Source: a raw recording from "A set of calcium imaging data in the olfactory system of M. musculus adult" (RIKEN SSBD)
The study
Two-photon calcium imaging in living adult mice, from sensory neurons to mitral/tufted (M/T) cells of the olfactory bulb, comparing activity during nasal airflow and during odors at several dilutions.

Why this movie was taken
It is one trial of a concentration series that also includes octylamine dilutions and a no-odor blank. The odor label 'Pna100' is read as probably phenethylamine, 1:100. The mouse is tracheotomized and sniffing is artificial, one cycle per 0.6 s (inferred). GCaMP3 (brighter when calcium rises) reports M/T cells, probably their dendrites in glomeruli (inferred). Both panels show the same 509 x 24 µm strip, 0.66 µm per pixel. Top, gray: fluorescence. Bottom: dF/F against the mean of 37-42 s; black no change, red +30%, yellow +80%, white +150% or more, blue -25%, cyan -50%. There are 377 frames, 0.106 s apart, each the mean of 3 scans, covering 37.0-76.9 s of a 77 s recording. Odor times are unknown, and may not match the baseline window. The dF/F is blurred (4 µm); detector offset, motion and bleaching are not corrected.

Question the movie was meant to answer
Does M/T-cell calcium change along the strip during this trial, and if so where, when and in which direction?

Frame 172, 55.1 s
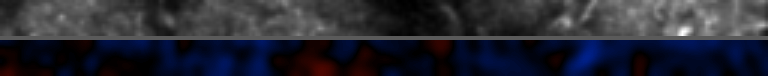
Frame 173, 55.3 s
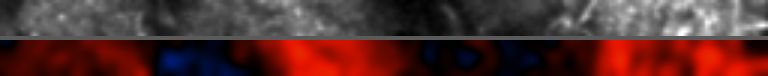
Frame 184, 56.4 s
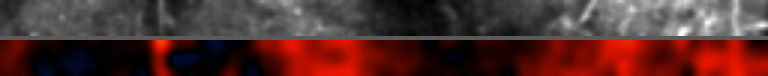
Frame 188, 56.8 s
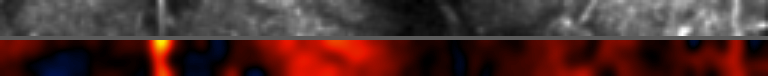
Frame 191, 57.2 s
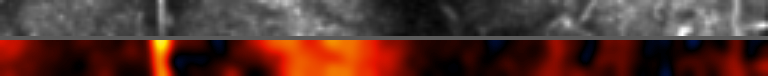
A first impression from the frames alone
A single process integrates the odor slowly and switches off while odor probably continues. Seen: the process brightens from about 55.5 s, climbs through the troughs of its neighbours to about 70% near 58 s, stays high at 58.6 s, is clearly weaker at 59.7 s and is nearly gone by 60.9 s. The outer half keeps pulsing at full height until about 62 s. The bright spot a few micrometers away, on the second-patch side, does not follow it, but lights up with the inner half after 70 s. Adjacent structures with opposite timing argue against a common focus change. Inference: an M/T dendrite passing through, or another labelled neurite, belonging to a different glomerulus with slow, self-terminating drive.

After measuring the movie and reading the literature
One nerve fiber's odor response ends early
In one trial of one odor, a thin nerve fiber in a mouse's smell center brightened over several sniffs and faded about two seconds before the odor probably ended, while a neighbouring patch kept pulsing; it also lit up in all three trials of a second odor but more quickly and without the full early fade.

Four tests this claim needs could not be run: a z-stack to the parent cell, an odor trace, a repeat of phenethylamine, and a way to tell adaptation from inhibition. What follows is therefore a timing result, not a mechanism.

A thin labelled process crosses the dark gap between the first two patches. It lights at odor onset in 4 of 4 odor trials and in 0 of 1 blank. In the phenethylamine trial its first step comes one frame after the fast outer half of the second patch. It then climbs over four to five sniffs, peaks near 58 s, falls to half at 59.9 s and is almost gone by 61 s. Without the display blur the rise is several-fold, about +420% in the cleanest rows, so blurring lowered the reader's figure and did not create the signal. Three-scan averaging, 0.1 s per frame, cannot create a rise and fall lasting seconds. The outer half meanwhile pulses almost undiminished until about 62.2 s.

That time is probably odor offset. The outer half steps down there in all three odor trials measured, beyond the steps in control periods, and not in the blank. On this reading the process loses half its signal about 2.3 s before the odor ends. A slowly waning odor sensed by a high-threshold element remains possible.

Lateral motion is unlikely: shift was at most 0.1 px and the bright spot 6 µm away stayed flat. Axial motion is less well excluded, as texture correlation fell to 0.85 beside the active half. In the blank the process does brighten after about 72 s, once sniff pulses stop, so it is not purely odor driven.

The inference that it belongs to another glomerulus is plausible but not shown. A patch at the left edge, about 100 µm away, follows it in all four odor trials (r 0.93-0.98), yet clearly better than the outer half in only one. The two also differ in mean level late in the blank.

The label 'slow and self-terminating' holds in 1 of 4 odor trials. With octylamine the process rises within a few tenths of a second, shows some sniff modulation, and declines partly while the outer half declines too. Odor and dilution are confounded.

The nearest work opened, PMC8059884, already describes facilitating and adapting M/T signals over repeated inhalations that vary with odor and concentration, some without respiratory coupling. What remains is one clear single-neurite example. The likely source paper could not be read.

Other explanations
1. Focus or lateral motion: against, shift at most 0.1 px, spot unchanged, absent in blank at this time. Small axial motion is untested (no structural channel), and texture correlation did fall in x 185-255. About 3%.
2. Odor waning from about 58.5 s, followed by a high-threshold element while the outer half is near saturation: not excluded. For: the outer half's per-sniff maxima are flat, and it declines slightly before 62 s (minima 0.48 to 0.37-0.52). Against: the outer half still falls each sniff to about 0.5 and a distinct step occurs at 62.2 s; the process responds to octylamine down to 1:2700. The right patch's early fall fits either view. About 20%.
3. A fixed slow-integrator property of this cell: count is against it, 0 of 3 octylamine trials; there 50% of peak is reached at 55.46 s in Oca300 and Oca900, about 0.2 s after onset, with a sniff component of 0.17-0.23 F0 against at most 0.10 at control frequencies. In Pna100 it is 0.026 against 0.075, not detected; near-saturated GCaMP3 could hide it.
4. A non-M/T neurite (juxtaglomerular cell or axon): untested, about 15%.
5. Bleed-through from neighbours: against, narrow peak with flat flanks, about 2%.

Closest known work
Nearest: PMC8059884 (passages opened). Glutamate signals on M/T dendrites, matched by M/T calcium, show facilitating, adapting and suppressive courses over successive inhalations, varying with odor and concentration in the same glomerulus, sometimes without respiratory coupling. Same: the class of behaviour, including odor dependence. What is left as new: one passing neurite that climbs, peaks and ends within an apparent 7 s odor, in a single trial.
PMC5890244 (passages opened): sister M/T cells respond with diverse, odor- and concentration-dependent timing; first sniff only.
PMC3610170 (passages opened): diffuse responses attributed to M/T lateral dendrites in anesthetized mice, so a driven process away from its glomerulus is ordinary; no self-ending response in the passages read.
PMC6597857 (passages opened): inhalation-linked M/T dynamics and suppression.
PMC4585128 (abstract only): habituation over 30 s odor from reduced peripheral input.
PMC5719977 (abstract only): mitral cells adapt to continuous odor.

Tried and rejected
Whole-height averaging after 62 s: contaminated by the neighbouring spot, replaced by top rows with side background. Free-frequency sniff fit: hit the 1.2 Hz trend limit, replaced by 1.667 Hz against 2.2-3 Hz controls, which detects the outer half's pulsing. Other vertical lines as the same cell: x=737 peaks by 55.9 s with the right patch, x=140 barely responds. Edge-patch correlation as proof of a shared glomerulus: weakened, since the outer half does nearly as well in 3 of 4 trials. My earlier use of the right patch's early fall against a waning odor is withdrawn, as it fits both views. Lateral shifts between movies (8 px blank, -2 px octylamine) were corrected. A check was cut off after Oca300 and a check within Oca2700.

